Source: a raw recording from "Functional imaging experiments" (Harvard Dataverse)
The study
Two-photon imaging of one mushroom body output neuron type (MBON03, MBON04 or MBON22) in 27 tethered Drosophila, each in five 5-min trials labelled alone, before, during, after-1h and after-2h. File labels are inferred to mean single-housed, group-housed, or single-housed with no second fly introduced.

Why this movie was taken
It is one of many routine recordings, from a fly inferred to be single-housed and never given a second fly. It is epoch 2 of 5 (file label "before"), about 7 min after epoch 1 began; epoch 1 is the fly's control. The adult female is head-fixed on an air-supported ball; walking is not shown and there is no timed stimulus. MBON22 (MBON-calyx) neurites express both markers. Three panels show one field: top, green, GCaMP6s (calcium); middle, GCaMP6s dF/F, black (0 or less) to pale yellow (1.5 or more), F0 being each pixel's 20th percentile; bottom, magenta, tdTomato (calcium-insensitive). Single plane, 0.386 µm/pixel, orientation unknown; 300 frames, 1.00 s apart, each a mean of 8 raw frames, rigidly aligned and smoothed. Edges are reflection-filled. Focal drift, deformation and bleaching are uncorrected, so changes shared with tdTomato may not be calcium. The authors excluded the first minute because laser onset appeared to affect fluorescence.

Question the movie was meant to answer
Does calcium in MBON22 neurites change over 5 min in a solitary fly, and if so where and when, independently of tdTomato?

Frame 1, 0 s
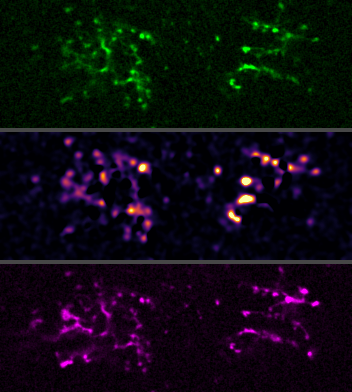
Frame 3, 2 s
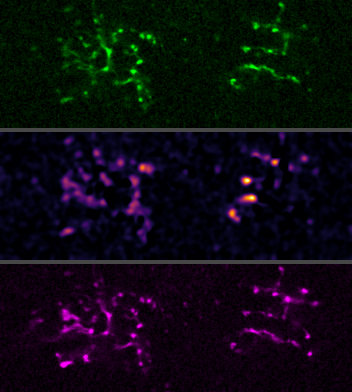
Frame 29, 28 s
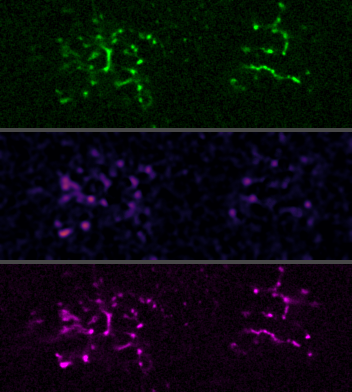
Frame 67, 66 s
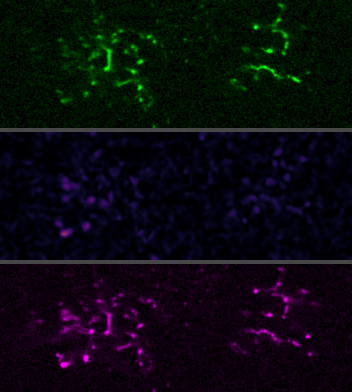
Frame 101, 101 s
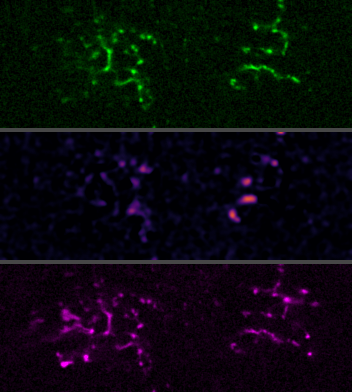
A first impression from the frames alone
Labelled neurites split into two sets, one fluctuating and one almost flat, that also differ in marker proportion. Measured in the notes: average GCaMP6s to tdTomato differs four- to fivefold between sets, with few intermediate sites. Outer sites fluctuate about fourfold, while inner ratios fluctuate by less than a tenth. The frames agree: outer sites are strong in tdTomato and weak in GCaMP6s. Both sets occur in both groups. Inference: these may be two cells or cell types in the driver line, or compartments of one neuron. If two cell types are labelled, a whole-field average under the name MBON22 would mix them and hide the active set.

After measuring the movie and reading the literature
Two sets of branches, one with lively calcium
In one fly meant to have a single brain cell type labelled, the labelled branches on each side of the brain fall into two sets: an outer set whose calcium rises and falls together on left and right, and an inner set that changes little and mostly does not follow it.

First, the limits. All five movies are one fly, and the tests that would name the cells (driver expression, single-cell labelling, tracing, other MBON22 flies) could not be run. So the division is seen; its cause is untested.

In the main movie 13 lateral and 61 medial sites separate by GCaMP6s/tdTomato ratio, with 0 of 74 sites near the threshold and a fivefold median difference. The low-ratio set lies laterally on both sides of a mirror line. Its ratio swings 3.3- to 4-fold, or about twofold on the left if background is not subtracted. The medial ratio changes 1.2- to 1.3-fold, mostly slow drift.

Left and right lateral sets rise and fall together at zero lag, r = 0.98 here and 0.89-0.97 in the other four epochs. Movement is the main worry, because raw tdTomato covaries with these swings. With tdTomato matched, lateral GCaMP still varies more than threefold. After removing each site's tdTomato and whole-field tdTomato patterns, left-right synchrony is still 0.89, and 13 of 13 lateral sites follow the opposite hemisphere at r>0.5, against 1 of 61 medial sites. Over the five epochs the counts are 76 of 78 and 3 of 291, repeats of largely the same sites. Yet 25 of 61 medial sites keep a weak coupling above chance in the main movie, so the sets are weakly coupled rather than independent. The lateral swing also shrinks with time: by epoch 5 its amplitude overlaps the medial set, though synchrony persists.

Processing is an unlikely source. Rigid alignment, 8-frame averaging and smoothing act on both sets alike; saturation and black clipping are small. A single plane does hide whether inner and outer neurites join, and averaging hides anything faster than a second.

The best reading, at about 55%, is two labelled cell types. MBON-calyx is known to send terminals to the crepine on both sides (PMC4273437); if the lateral set is that arbor, bilateral synchrony is expected. A second, weakly coupled, mirror-symmetric arbor is then unexplained by one cell. Compartments of one cell type (about 30%) and an inner cell with high resting calcium remain open. The ratio itself cannot decide, since resting calcium affects it and the gap varies from 6.2- to 3.3-fold.

In practice, lateral neurites give 11% of the green light here and pooling dilutes their fluctuation about eightfold without erasing it. The record mentions masks; the paper was not found, so the authors may have separated the sets. What is left as new is the two-set division with a left-right-shared signal, in one fly.

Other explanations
1. Compartments of one neuron type, about 30%. For: same driver, neurites abut, weak residual coupling. Against: needs a sharp mirror-symmetric border with little coupling, and known dendrites lie in other neuropils than the bilateral terminals (inference).
2. Inner cell has high resting calcium, saturated indicator or poor health, about 10% as sole cause of the split. Compatible with either anatomy; no test here excludes it.
3. Left cell versus right cell of one type, about 3%. Against: mirror cells would not both be lateral.
4. Motion, focus, bleaching, bleed-through or display as the whole lateral signal, about 2%. Against: tdTomato matching, background ring (0.004 vs 0.072), unsaturated pixels, no black clipping (0.9% zero pixels in the left lateral set), synchrony after tdTomato-pattern removal. In favour of a partial contribution: raw tdTomato covaries with the swing.

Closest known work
Nearest: PMC4273437 (opened), anatomy of MBON-calyx with bilateral crepine terminals, drivers MB622B and MB242A. Same: cell type, bilateral layout. Left as new: a two-set division by marker ratio and calcium in a recording labelled MBON22, and a left-right-shared slow signal in one set.
PMC4273436 (opened): lists MB622B and MB242A with MBON-calyx only among MBONs; warns generally of off-target and cell-type-dependent expression. Not this case.
PMC10945696 (opened): labelled cell number and off-target expression vary with reporter. General; no MBON22 match.
PMC7909955 (opened): MBON22 connectivity, e.g. input to MBON24; anatomy only.
PMC10168698 (opened): walking changes activity brain-wide, some serotonergic regions inhibited; no MBON22 in the passages read.
PMC5465319 (opened): only cites Placais 2012 on slow oscillations in dopaminergic neurons; that paper was not opened.
PMC11778931 (opened): driver lines and erroneous projections; no MBON22 match.

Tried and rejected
- Regular oscillation: only epoch 3 has autocorrelation peaks (42 and 82 s, r 0.24-0.29); elsewhere irregular bouts.
- Full independence of the inner set: withdrawn. The inner left and right sets also share small changes (r 0.72-0.83), largely predictable from tdTomato in most movies.
- Marker proportion as independent proof of two cell types: rejected.
- Carrying the main masks to epochs 4-5 by rigid shift falsely gave r 0.24 in epoch 4; per-movie masks gave 0.92. A check stopped in the last epoch because a fixed cutoff left no right sites; a check failed on an argument and was rerun as a check.
- "Pooling hides the active set": only dilutes it, 0.045 versus 0.384 SD/median, and the pooled trace still correlates 0.79 with the lateral set. Pooled also correlates 0.77 with the inner set.

